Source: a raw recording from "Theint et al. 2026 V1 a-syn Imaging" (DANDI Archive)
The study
The authors inject primary visual cortex (V1) of Thy1-jRGECO1a mice with alpha-synuclein pre-formed fibrils, which seed aggregates like those of Lewy body dementias, or with a control solution, then image the awake mice through a cranial window over the following months.

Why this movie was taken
It is one of many recordings collected to compare spontaneous and visually evoked activity; it was not chosen for what it shows and may be uneventful. Mouse 329, awake and head-fixed, 4 months after injection (fibrils or control not stated), upper layers of V1, 85 µm deep, two-photon. jRGECO1a, a red calcium indicator, brightens in neurons and their processes when they fire; it does not report aggregates. Left: fluorescence. Right: the same field as rise above each pixel's 30th percentile in this clip, black 0% to white +60%; faint flickering grain is photon noise. By protocol, gratings in one of 8 directions appear for 1 s with 3 s of gray between; onsets and directions are not in the file. 150 frames, each averaging 4 raw frames (0.4 s apart), 0 to 59.6 s, an excerpt of a longer recording. Pixels 1.1 µm. Frames rigidly aligned and smoothed; motion in depth and bleaching uncorrected.

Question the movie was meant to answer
What activity, if any, appears in this V1 field while the mouse views gratings, and where and when?

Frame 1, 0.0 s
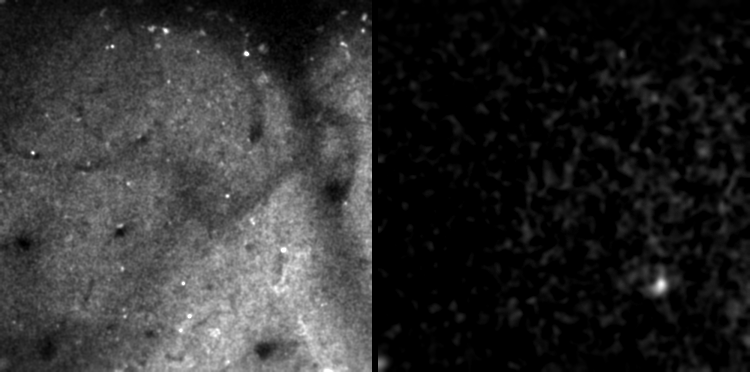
The tissue here is the superficial neuropil of V1, at about the layer 1 to layer 2 border: a dense felt of apical dendrites from deeper pyramidal neurons, mixed with local and long-range axons. Thy1-driven jRGECO1a fills many of these processes, too fine to resolve singly, so they merge into a diffuse glow. Blood vessels carry no indicator and appear as dark spots and branching bands, the broadest probably shadows of pial vessels above. The small, very bright puncta are probably indicator accumulated in lysosomes, as reported for jRGECO1a (PMC4846379), rather than active neurons.

When a neuron fires, calcium enters through voltage-gated channels and jRGECO1a brightens, then fades quickly: in Thy1-jRGECO1a mice half the signal was lost in about 0.1 to 0.2 s after the last response peak (PMC6181368). In mouse V1, gratings typically drive scattered orientation-tuned neurons and, more reliably, the neuropil as a whole (PMC5519560), while arousal and running can also shift the whole neuropil. The recording probes both evoked and spontaneous activity, which seeded alpha-synuclein might alter, though this animal's treatment is unknown.

At this moment the network is mostly quiet. One compact site is strongly active, at the end of a bright, hooked process in the neuropil between the large vessels, so probably a dendrite or small soma; a weaker site is cut off by the field's edge. The rest is near photon noise, and one frame cannot link either site to a grating.

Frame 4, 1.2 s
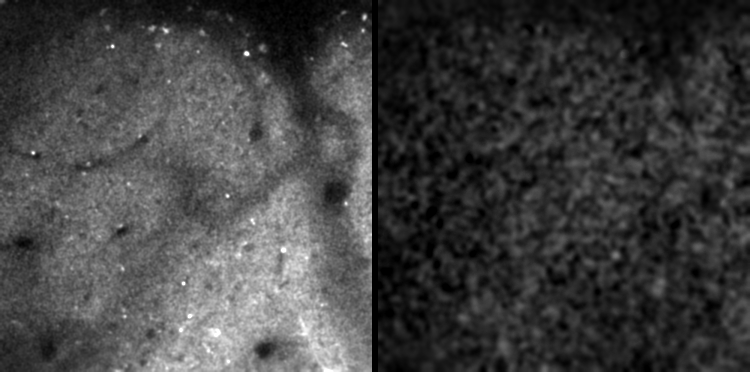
The neuropil brightens almost uniformly, by about 7% at 0.8 s and 9% at 1.2 s. A shared input is probably raising calcium in many processes at once, either a grating response or a change in arousal or running; no onset is marked. The very bright puncta gain little as the neuropil around them rises, so this is calcium rather than a change in illumination.

The compact site at the end of the hooked process dims at 0.4 s and brightens again at 0.8 s, when the hook itself also lights up, and is back to baseline by 1.2 s. Two brief bursts of firing explain this well, because jRGECO1a in Thy1 mice loses half its signal in 0.1 to 0.2 s. An elongated process near the lower edge also brightens at 0.8 s only, and a thin process nearer the field's side edge stands out at 1.2 s. The vessels and puncta keep their places, so nothing suggests that the tissue moved enough to produce these signals.

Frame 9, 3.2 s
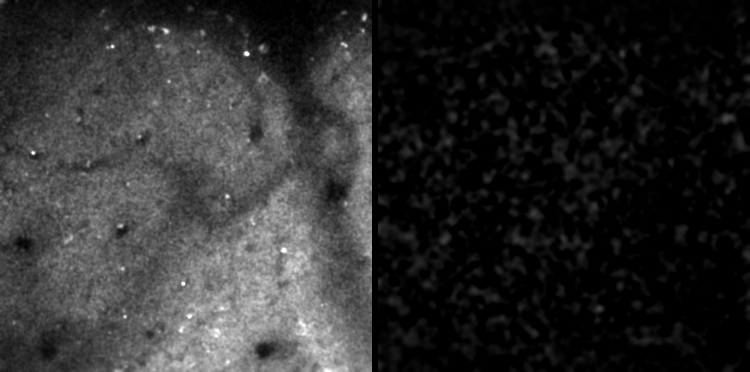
The shared rise in the neuropil winds down, and two neurons fire briefly as it falls. The diffuse signal declines in steps from 1.2 s to near baseline at 3.2 s. That is much slower than jRGECO1a itself decays, so the common input probably tapers off rather than stopping at once.

At 2.0 s, a small round soma in the left neuropil brightens sharply as a ring with a darker centre, as expected when the nucleus excludes the indicator. It holds at 2.4 s and is largely gone by 2.8 s. A tapered body on the thin process near the field's edge brightens only at 2.0 s, with a thin process rising from its apex. This is probably a small pyramidal soma and the base of its dendrite. Each comes and goes while the vessels and puncta around it stay as they were, so both are probably real calcium transients. Their shared onset could reflect a grating or spontaneous firing.

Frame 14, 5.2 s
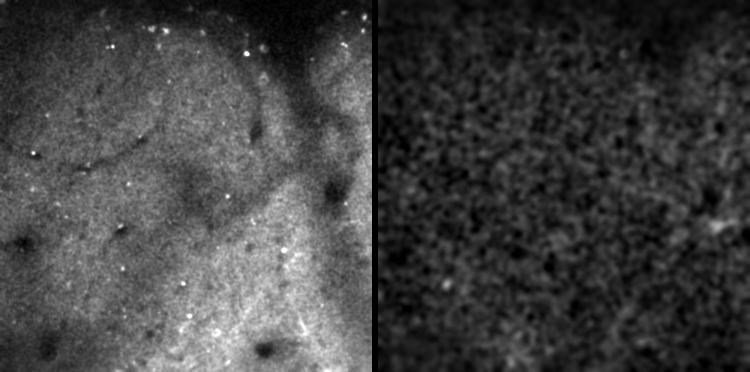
The neuropil enters a second shared rise, probably because a common input is again raising calcium in many processes at once. After staying near baseline through 4.0 s, it brightens at 4.4 s, more strongly in the upper part of the field, then evens out and peaks at 5.2 s, about 9% above its resting level. The first rise peaked at 1.2 s, exactly 4.0 s earlier. That is the spacing of the gratings, so visual drive is plausible, although two events cannot establish it and arousal remains possible. The vessels and puncta do not change with the rise.

A few sites stand out. One near the upper pial vessel brightens at 4.4 and 4.8 s, and another, in the lower left neuropil, at 4.8 and 5.2 s; both are plausible small calcium transients. An elongated process beside a large vessel lights up at 5.2 s, probably a dendrite or axon firing.

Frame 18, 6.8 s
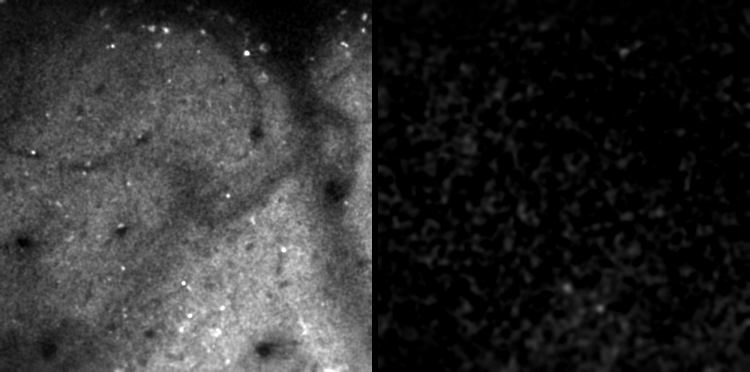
The second shared rise now subsides, probably because the common input has eased. Much of it is lost by 5.6 s, within one 0.4 s step, which the quick decay of jRGECO1a in these mice allows. A low level then lingers through 6.4 s, mainly in the lower neuropil, and only nears baseline at 6.8 s, so some input to the neuropil outlasts the main event.

The process beside the large vessel is a dimmer, rounder patch at 5.6 s and gone by 6.0 s, as expected for a brief transient. A soft, compact site on the opposite side of the field peaks at 5.6 s and fades at 6.0 s, plausibly a small calcium transient. Below the diagonal vessel, a tiny spot right beside a bright punctum is raised at 6.4 and 6.8 s while the punctum itself stays put. This is probably a bouton or short piece of dendrite, though weak.

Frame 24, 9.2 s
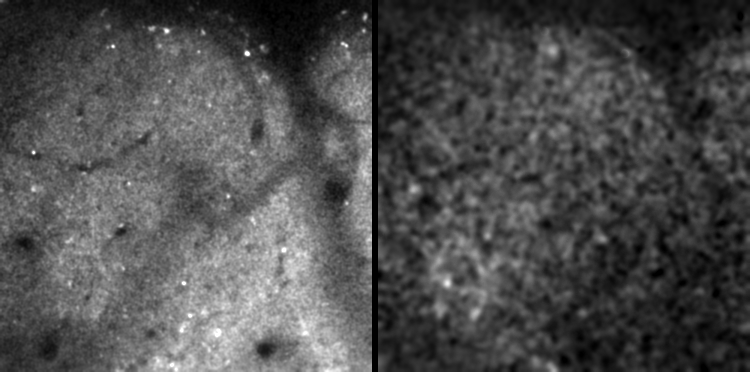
The neuropil enters its third and so far strongest shared rise, as many processes again receive a common input. The diffuse signal is already at a low level from 7.2 s, wavers through 8.8 s, then jumps to a sharp peak at 9.2 s, about 14% above rest. The three peaks, at 1.2, 5.2 and 9.2 s, are spaced exactly 4.0 s apart, which now favours gratings as the timing signal. The slow build-up before the jump does not follow that beat, so arousal or other ongoing activity probably adds to it. The pattern of vessels is unchanged.

The compact site on the hooked process between the large vessels, active at the start of the movie, brightens again at 7.2 s, dims at 7.6 s and is almost gone by 8.0 s. The spot in the lower left neuropil, seen at 4.8 and 5.2 s, returns at 8.4 s and again at 9.2 s, now within a patch of crossing, bright fine processes. These are probably dendrites or axons active together.

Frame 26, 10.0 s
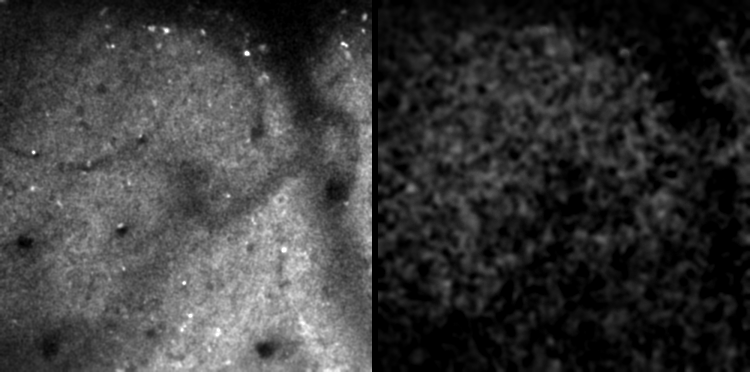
The third shared rise falls away quickly, probably because common input to the neuropil has eased. The diffuse signal drops from about 14% above rest at 9.2 s to 9% at 9.6 s and 5% at 10.0 s. It falls unevenly: the neuropil below the broad diagonal vessel loses it first, while the upper left neuropil keeps most of it. Different processes may therefore carry the input for different times. A slight tilt of the tissue could mimic this, but the vessels and puncta show no matching change.

The patch of fine processes active at 9.2 s is almost gone by 9.6 s. That speed suits a brief, synchronous calcium transient reported by this fast indicator. The spot persisting near the left edge overlies a bright punctum, so it is weak evidence for activity.

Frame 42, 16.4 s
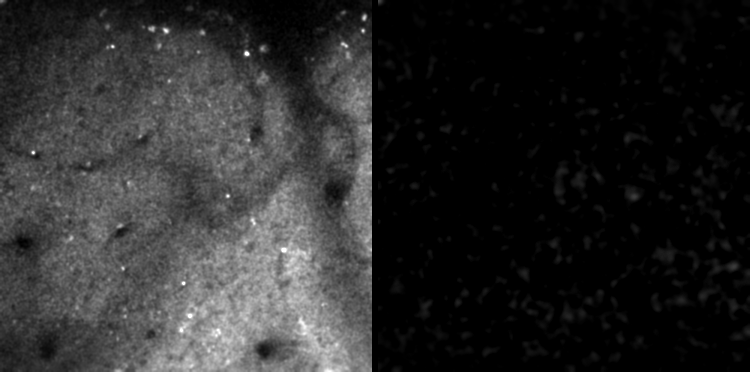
The neuropil goes through another, slower shared rise before returning to baseline. At 10.4 to 11.2 s the signal persists in the upper left neuropil but is mostly lost below the diagonal vessel. It recovers from 11.6 s and spans much of the field at 12.0 s, probably through renewed common input. It holds at a lower plateau until about 13.6 s, fades first below that vessel again, and is almost gone by 16.4 s. No distinct peak marks 13.2 s, the next step of the 4 s spacing, so this slow rise seems to be ongoing activity rather than a simple grating response. The repeated regional order suggests that input differs between regions, although a slow tilt of the tissue remains possible.

One neuron fires clearly among the puncta in the lower neuropil. A small soma, bright as a ring around a dark nucleus, appears at 15.2 s, peaks at 15.6 s, is fading at 16.0 s and has gone by 16.4 s, while the neighbouring puncta stay the same. It fires as the neuropil is falling silent, so its burst does not depend on a shared rise.

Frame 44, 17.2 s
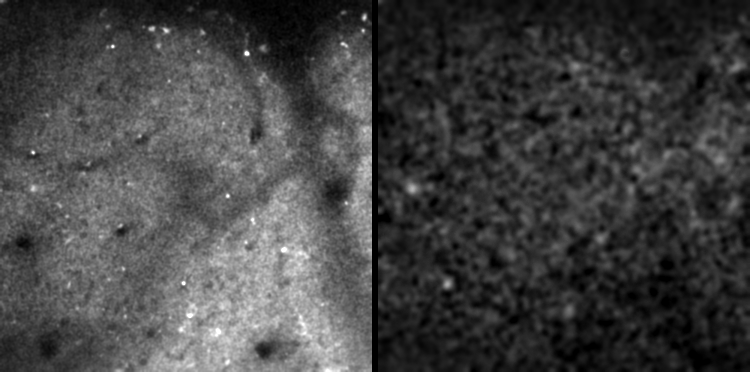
The neuropil begins another shared rise from near baseline, as common input again raises calcium in many processes. It brightens faintly by 16.8 s, then reaches about 10% above rest at 17.2 s, a jump of 8% in 0.4 s. This peak comes 8.0 s after the one at 9.2 s, so it falls back on the 4 s spacing of the gratings. The neuropil below the diagonal vessel again shows the weaker signal, so the regional bias seen during earlier declines also appears as this rise builds. Vessels and puncta are much the same at both steps, which argues against movement as the source.

The spot in the lower left neuropil that was active around 5 and 9 s brightens again at 17.2 s, so it is probably a small dendrite or axon that tends to join the shared rises. The soft site near the left edge, faint at 16.8 s and stronger now, lies where a transient peaked at 5.6 s. It also overlies accumulated indicator, so its firing is less certain.

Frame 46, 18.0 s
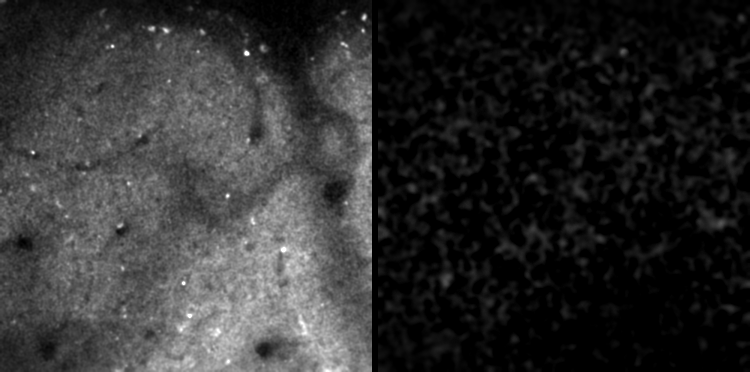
The neuropil loses its shared rise within about 0.8 s, probably because a brief common input has ended. The diffuse signal halves by 17.6 s, lingering most in the upper neuropil, and is at baseline by 18.0 s. A rise and fall this compact is what a 1 s stimulus should give when read out by jRGECO1a, which decays in a fraction of a second here. The match is suggestive only, because no grating onset is marked. The vessels and puncta stay in place throughout, so the fall is a loss of calcium rather than a change of focus.

The elongated process just below the large dark vessel, active at 5.2 s and again near 13.6 s, brightens at 17.6 s and is nearly gone by 18.0 s. A weaker site near the diagonal vessel shows at 17.2 and 17.6 s, then fades. The lower left spot dims stepwise, as a calcium transient would.

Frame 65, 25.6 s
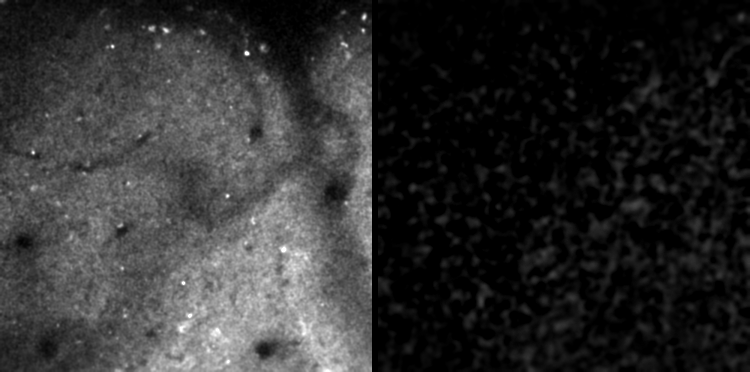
The neuropil goes through a train of shared rises, as common input to many processes returns again and again. The diffuse signal is up by 19.2 s, stays high with a peak at 21.2 s, drops to baseline by 22.8 s, climbs again to a peak at 23.6 s, and after a dip at 24.4 s peaks once more at 24.8 s. Only the 21.2 s peak sits squarely on the 4 s spacing of earlier ones. The 23.6 s rise comes too early for it, so spontaneous or arousal-linked input probably adds to any visual drive. At 25.6 s the weak remainder lies toward the right, reversing the earlier bias, so regional differences are not fixed.

Several small elements fire. At the border of the lower neuropil an elongated process brightens at 20.0 to 20.4 s, and a site beside it at 21.2 s. Among the lower puncta a ring-like cluster fills in at 21.2 to 21.6 s and again at 23.2 s, perhaps a small soma. At 23.6 s three sites light up together in the lower neuropil, the strongest being the hooked process that fired at 0 to 0.8 and 7.2 s. By 24.0 s it is dimming, as the process below the large dark vessel brightens.

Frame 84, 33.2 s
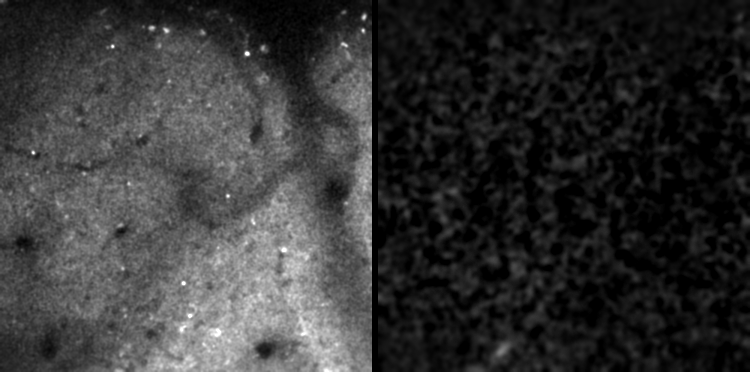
A single neuron gives the clearest firing event so far, and it starts before the neuropil joins in. While the field is almost silent, a compact site in the left neuropil brightens at 28.4 s and is intensely bright from 28.8 to 29.6 s, nearly twice its resting fluorescence. It has a triangular outline and darker centre, as expected for a small soma whose nucleus excludes the indicator. Sustained firing for about a second explains this. The cell drops sharply at 30.0 s, as this fast indicator should, then flares once more at 30.8 s, a second, weaker burst.

The neuropil rises only from 29.2 s and peaks again at 30.4 and 31.6 s before easing by 33.2 s, later favouring the upper right. The 29.2 s peak fits the 4 s spacing of earlier ones and the others do not, so visual and ongoing inputs are probably mixed.

At 32.0 s, the ring-like cluster among the lower puncta fills in again, which favours a soma firing there over accumulated indicator. At 32.4 s a second, round soma lights up weakly about 44 µm from the first; it stands where a ring-shaped cell fired at 2.0 s. An elongated site near the lower edge at 33.2 s may be a dendrite.

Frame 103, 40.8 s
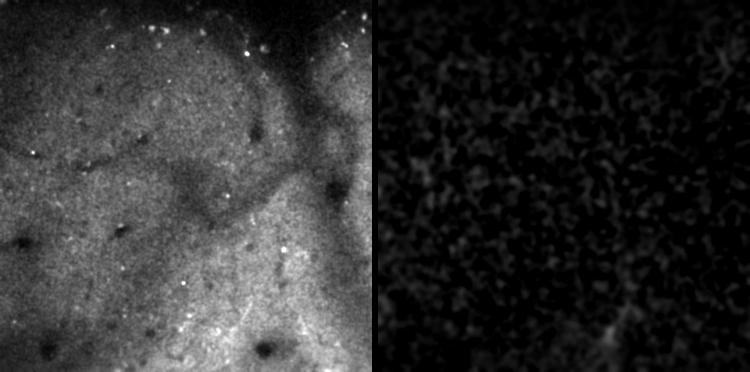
The neuropil passes through several shared rises and then quiet gaps, while neurons fire one after another on their own schedules. The diffuse signal is high almost field-wide at 34.4 and 34.8 s, persists mainly in the left and upper neuropil at 35.6 s, returns briefly at 37.6 s, and is nearly absent at 38.4 and 38.8 s. A mostly lower return at 39.6 s becomes field-wide at 40.0 s and has eased by 40.8 s. None of these peaks falls squarely on the 4 s spacing, so ongoing input probably dominates here.

At 35.6 s the triangular soma that burst at 28.4 to 29.6 s fires again, briefly, its outline now only partly lit. At 36.0 s a spot beside a bright punctum below the diagonal vessel brightens while the punctum stays unchanged, probably a bouton or bit of dendrite. The hooked process between the large vessels, already active three times, fires at 36.4 and 36.8 s. An elongated process near the lower edge follows at 37.6 s, a patch of processes beside a small vessel at 39.2 s, and a thin oblique process at 40.4 to 40.8 s. Such asynchronous, repeated events at fixed places are probably local firing.

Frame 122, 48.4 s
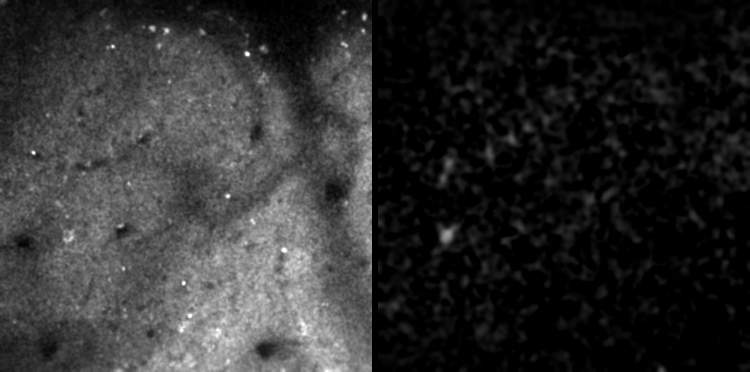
The neuropil stays mostly quiet, with only weak shared rises, until a small soma in the left neuropil fires at 48.4 s. That cell brightens as a round ring with a darker centre, as expected when the nucleus excludes the indicator. It is not the triangular neuron that burst at 28.4 to 29.6 s, which lies about 44 µm away and stays dark now. Its place and shape match the round soma that fired at 2.0 to 2.4 s and weakly at 32.4 s. The vessels and puncta around it hold their positions, so a brief burst explains the event better than a change of focus.

The diffuse signal drops suddenly at 41.6 s and stays near zero through 44.0 s, with a weak remnant on the right, so 40.8 s was not the quiet floor. A faint rise at 44.4 to 44.8 s, strongest on the right, is followed by a broader one that occupies mainly the lower neuropil at 46.0 s, peaks at 46.4 s and is gone by 47.2 s, probably as mild common input comes and goes. These rises do not follow the 4 s spacing. The oblique process is no longer active by 42.0 s.

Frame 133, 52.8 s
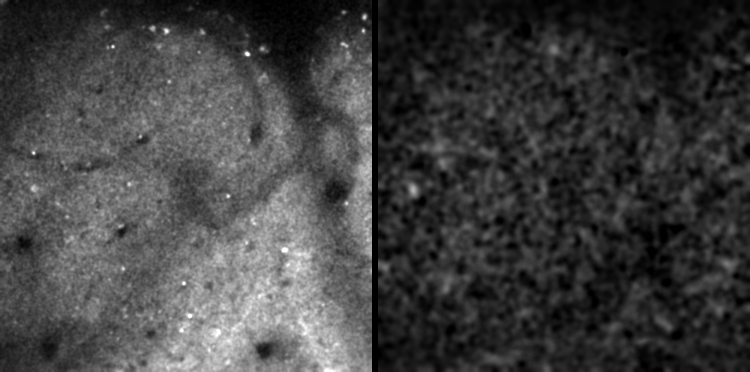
The neuropil rises and falls weakly, reaches one of its quietest states, then enters a stronger shared rise, probably as common input to many processes returns. The diffuse signal is modestly up at 48.8 and 49.2 s, persists mainly in the lower neuropil at 50.0 s and is almost absent at 50.4 s. It stays weak through 52.0 s, on the left at 51.2 s, before climbing at 52.4 s to about 9% above rest at 52.8 s, nearly field-wide. The bright puncta and vessel shadows do not change with this climb, so it is calcium rather than focus.

The round soma is already dim at 48.8 s and close to baseline by 49.2 s. A single short burst would fade this fast, because the indicator loses half its signal in 0.1 to 0.2 s in such mice. At 52.4 and 52.8 s the soft compact site near the left edge brightens again, where earlier transients peaked at 5.6, 17.2 and 32.4 s. It may be a small soma or dendrite slightly out of focus that is active with some of the shared rises.

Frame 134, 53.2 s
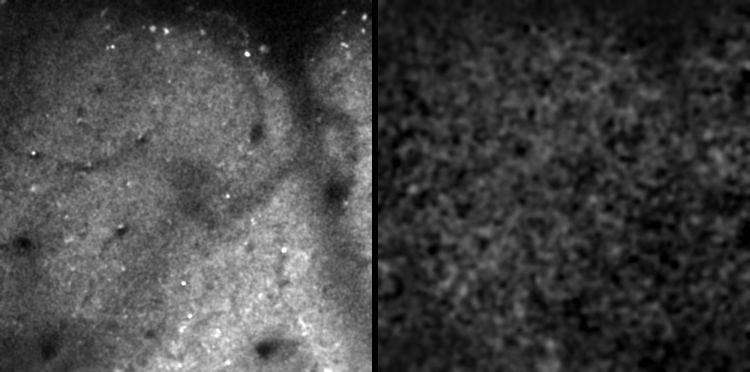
The neuropil holds its shared rise for a second sampled frame, so many processes still carry raised calcium from a common input. The diffuse signal at 53.2 s is slightly stronger than at 52.8 s, about 10% above rest, and weakest toward the lower right. It peaks 4.0 s after the smaller rise at 49.2 s and 36.0 s after the one at 17.2 s, both whole numbers of the 4 s grating cycle. A grating is therefore a plausible trigger, though no onset is marked. The vessels and puncta are unchanged, so focal depth is an unlikely explanation.

The compact site near the left edge is fading, as expected when a brief transient ends. A faint ring-like profile near a bright punctum below the diagonal vessel shows no clear rise, so it is probably a soma at rest.

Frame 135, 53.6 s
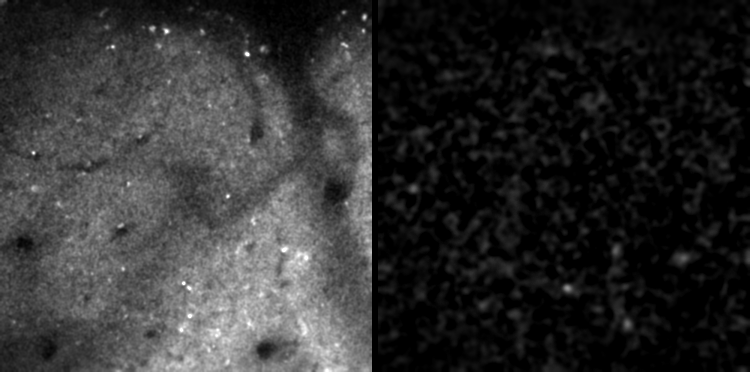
The neuropil loses its shared rise within one 0.4 s step, because the common input to it has ended. The diffuse signal drops by about 9% of the mean, almost field-wide, to near baseline. jRGECO1a in Thy1 mice decays fast enough for this, with half the signal gone in 0.1 to 0.2 s. Focus does not explain it: the vessels keep their contrast, and the bright puncta, which would dim if the plane moved or the light fell, stay equally bright on average. So sharp an end suits a brief, timed drive such as a 1 s grating better than a slow swing of arousal, although no onset is marked.

The few local sites left lie mostly below the diagonal vessel. One is the small spot beside a bright punctum that was raised at 6.4 to 6.8 and 36.0 s; it returns while its neighbour stays unchanged, so a local calcium transient in a bouton or piece of dendrite is probable. Another, weaker, lies near the faint ring-like profile and remains ambiguous.

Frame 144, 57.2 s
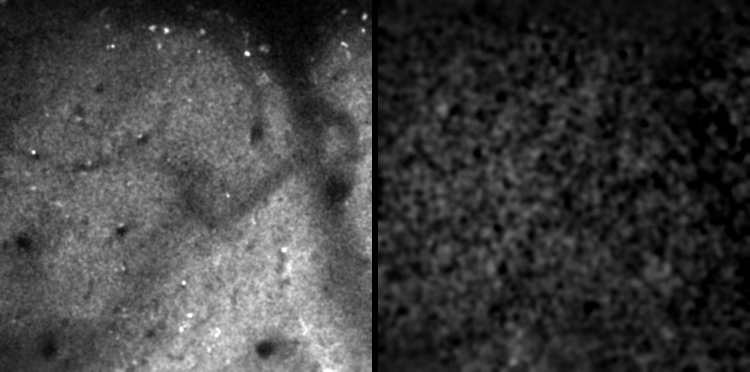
The neuropil falls almost silent, then enters another shared rise, as common input to many processes withdraws and returns. At 54.4 and 54.8 s the diffuse signal is nearly absent, among the quietest states so far, although slow bleaching may lower this floor. It returns faintly by 55.2 s, toward the right, is present in the lower neuropil at 55.6 s and spreads by 56.0 s. It is strong by 56.8 s, now favouring the left neuropil, and peaks at 57.2 s, 4.0 s after the 53.2 s peak. The climb starts well before that moment, so a slow shared input probably precedes any grating response. The changing bias again argues against a fixed regional difference, and the steady vessels and puncta make this calcium rather than focus.

At 56.0 s the triangular soma in the left neuropil fires again, lit along its base and one process. It is the cell that burst at 28.4 to 29.6 s and fired at 35.6 s. Its signal is less than half as strong at 56.4 s and gone by 56.8 s, a normal decay for a short burst.

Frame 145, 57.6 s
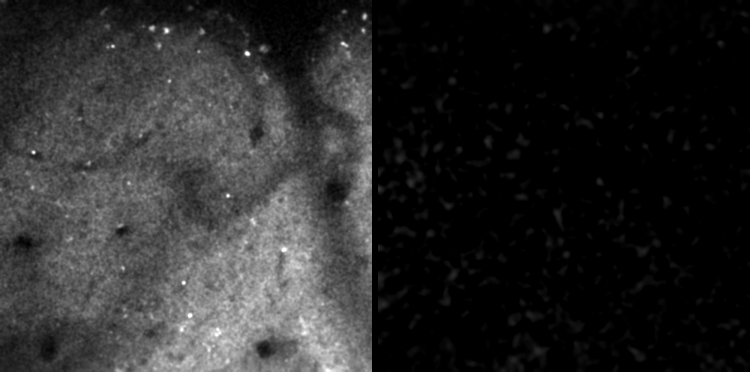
The neuropil loses its shared rise within one 0.4 s step, the steepest fall in the movie so far at about 11% of the mean, because common input to its processes ends. The signal drops almost field-wide to near baseline, leaving only weak remnants. It repeats the loss at 53.6 s, exactly 4.0 s earlier, and both follow peaks spaced like the gratings. A drive that switches off at a fixed time in each cycle would produce this, and jRGECO1a in Thy1 mice decays quickly enough to follow it.

A change of focus is not needed and not supported. The vessel shadows keep their contrast and the bright puncta keep their brightness across the step. The fall scales with how much indicator each patch of neuropil holds, as a calcium signal should.

No neuron clearly fires. A thin streak beside the diagonal vessel is weak and may be noise at the vessel's edge.

